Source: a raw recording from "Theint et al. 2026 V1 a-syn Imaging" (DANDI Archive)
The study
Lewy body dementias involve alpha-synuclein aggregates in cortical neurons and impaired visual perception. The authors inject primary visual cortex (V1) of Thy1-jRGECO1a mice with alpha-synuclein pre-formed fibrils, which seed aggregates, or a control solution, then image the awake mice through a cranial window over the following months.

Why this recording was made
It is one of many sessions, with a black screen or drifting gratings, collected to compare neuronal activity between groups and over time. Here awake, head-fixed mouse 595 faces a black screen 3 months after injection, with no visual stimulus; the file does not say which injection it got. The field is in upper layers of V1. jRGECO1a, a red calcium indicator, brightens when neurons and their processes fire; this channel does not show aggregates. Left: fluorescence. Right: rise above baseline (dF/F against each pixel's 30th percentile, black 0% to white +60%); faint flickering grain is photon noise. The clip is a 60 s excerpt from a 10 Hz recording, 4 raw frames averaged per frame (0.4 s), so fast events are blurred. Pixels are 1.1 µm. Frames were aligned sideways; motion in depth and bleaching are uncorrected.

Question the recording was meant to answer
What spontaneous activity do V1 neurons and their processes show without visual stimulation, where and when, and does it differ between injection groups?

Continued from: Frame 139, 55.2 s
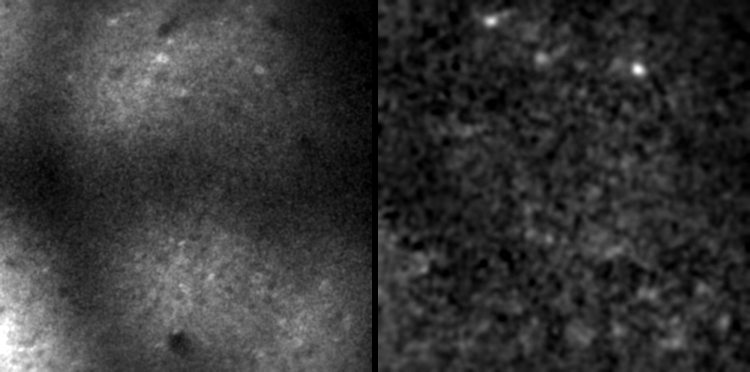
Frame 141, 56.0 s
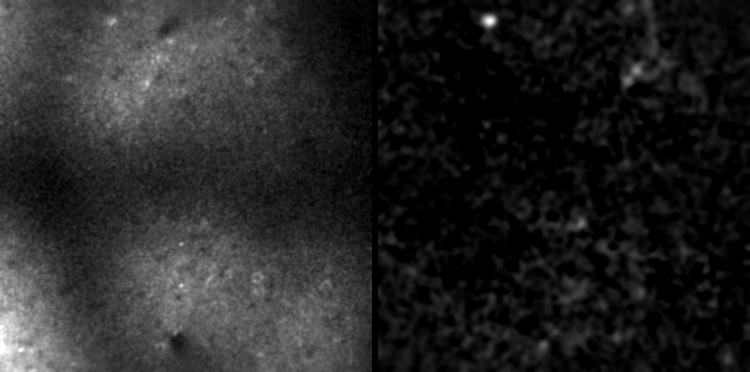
One upper-edge neuron outlasts its companions, so the three sites that rose together at 55.2 s did not share one lasting burst. Its compact soma reaches the top of the scale at 55.6 s and remains bright at 56.0 s, while the field around it loses about 9% of its light. A general brightness change would not spare one cell, and the indicator would have cleared within a frame, so it probably added spikes after its first rise. The tail beside it is lost as the soma peaks, which weakens its reading as an active process.

The other strong upper soma is just as bright at 55.6 s as at 55.2 s, so it too kept spiking, then gives way at 56.0 s to a weak, two-lobed signal. The second lobe, about 15 µm away, matches a cell that fired at 24.8 and 50.8–51.2 s, so two adjacent somata are likelier than one cell's cytoplasm. The third, weakest site is gone by 55.6 s.

In the lower patch, ring-shaped somata stay visible without a matching rise. The pattern of rings and puncta has largely recovered from the shift at 54.8 s, so the field-wide dimming here looks more like a brightness change or falling neuropil calcium than movement.

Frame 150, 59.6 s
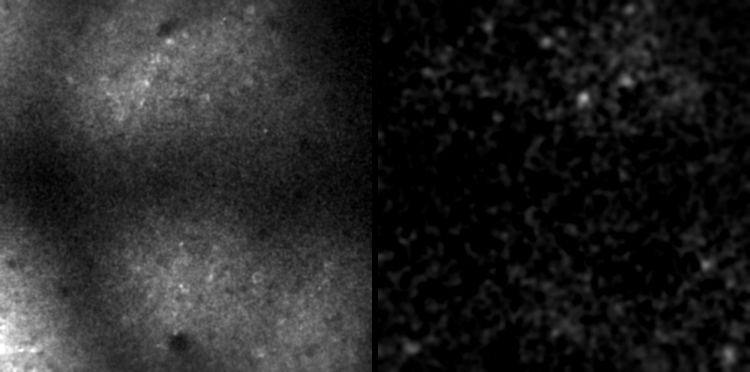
The neurons end the excerpt in overlapping firing, with some cells active far longer than others. At 56.4 s the upper-edge soma is still bright and the second upper soma of 55.2 s fires again; both are lost by 56.8 s. A lower soma bordering the shadowed band, weakly raised at 56.0 s, peaks at 57.2 s and is gone by 57.6 s, suggesting a short burst.

An upper-patch soma, the one active at 24.8 and 50.8–51.2 s, lights at 57.2 s, peaks at 57.6 s and stays raised at about half that height to the end, 2.4 s later. With so fast an indicator this needs ongoing spiking, the longest run in the excerpt. Two lower sites are also raised for more than a second from 57.6 s. Two neighbours at the lower patch's lateral edge, about 35 µm apart, stand out together at 59.2 s and nearly vanish by 59.6 s, when another upper soma takes over. Local drive could link the pair, but so could chance.

The diffuse lower-patch rise at 57.6 s reverses while rings and puncta keep their pattern, so brief neuropil input is possible. Without the injection group, this firing cannot be linked to aggregates.

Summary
Upper-layer V1 neurons, mainly excitatory in Thy1 lines, brighten when spikes admit calcium that binds jRGECO1a, then dim within a fraction of a second (half-decay about 0.11–0.18 s in anaesthetised mice, PMC6181368). Without visual input, recurrent, thalamic and arousal-related drive can still make them fire. Here firing was sparse and changed hands constantly: about 65 sites responded, usually one or two at a time. Roughly two thirds of the responses lasted a single frame, consistent with short bursts; others persisted for a second or more, implying repeated spiking (2.4–4.4, 22.8–24.0, 31.2–32.4, 36.4–37.2, 57.2–59.6 s). More than half of the sites fired again at least 2 s later, so a limited set of cells kept returning. Several cells overlapped at 0.8, 6.8, 8.8, 11.2, 14.8, 18.4–18.8, 21.6, 24.0–24.4, 30.8, 40.8–42.0 and 44.4 s, and these groups mostly broke up within about a second. Responses reached the top of the scale at 6.8, 18.4, 24.4, 30.8, 31.6 (two cells), 39.6, 44.4, 45.6 and 55.6 s. Field-wide dips of 6–13% (5.6, 10.0, 16.4, 20.4–20.8, 36.8, 38.4, 43.6 s) left rings and puncta unchanged, so they reflect brightness or shared neuropil calcium rather than depth. Clear tissue movement occurred only at 54.4–54.8 s.

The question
The movie answers this partly. It shows sparse somatic activity in both neuropil patches without visual stimulation. The number of cells active together was not clearly greater than expected from independent cells with the same activity (p about 0.06–0.09, and 0.4 without the dim frames). A second session from this mouse gave the same result, whereas two other mice in the dataset showed clear coordination by the same measure; these are single minutes with unknown injections, so they cannot be read as a group difference. The best evidence for firing is at 36.0 s, when a soma already in view brightened while its neighbours did not, at 36.8 and 55.6–56.0 s, when one cell stayed bright as the field dimmed, and at 44.4 s, when the adjacent punctum hardly changed. Process activity is unresolved: elongated sites, including a streak at 48.8 s, were near the noise. Diffuse rises could be neuropil input or brightness changes. Activity beneath the vessel shadows is probably underestimated.

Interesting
1. Two somata about 22 µm apart, bordering the shadowed band, rose in quick succession twice (40.8–41.2 and 45.6–46.0 s). This could reflect shared local input. Confidence is low, because across all sites near neighbours were no more correlated than distant ones. Test: compare pairwise correlation against distance with shuffled data over whole motion-corrected sessions.

2. More cells tended to be active when the whole field was brighter (correlation about 0.4), most strikingly at 44.0–45.2 s, without the loss of fine structure expected of a depth shift. Neuropil and cells may share drive, or brightness changes may help cells cross detection. Confidence is moderate for the coincidence, low for the cause. Running is one candidate, although in darkness fewer V1 excitatory neurons respond to it than with visual stimuli (28% against 47%, PMC5030095). Test: record running, pupil and a calcium-independent fluorophore.

3. At 54.4–54.8 s, a rise centred on the shadowed band opposed dimming at the edges as fine structure blurred, and mostly vanished by 55.2 s. The band had been brightening relative to the patches at 35.6 s and from about 43 s. Tissue tilt is likeliest, but a change in overlying vessel calibre is possible. Confidence is moderate that it is not neuronal firing. Test: label plasma and image several depths rapidly.

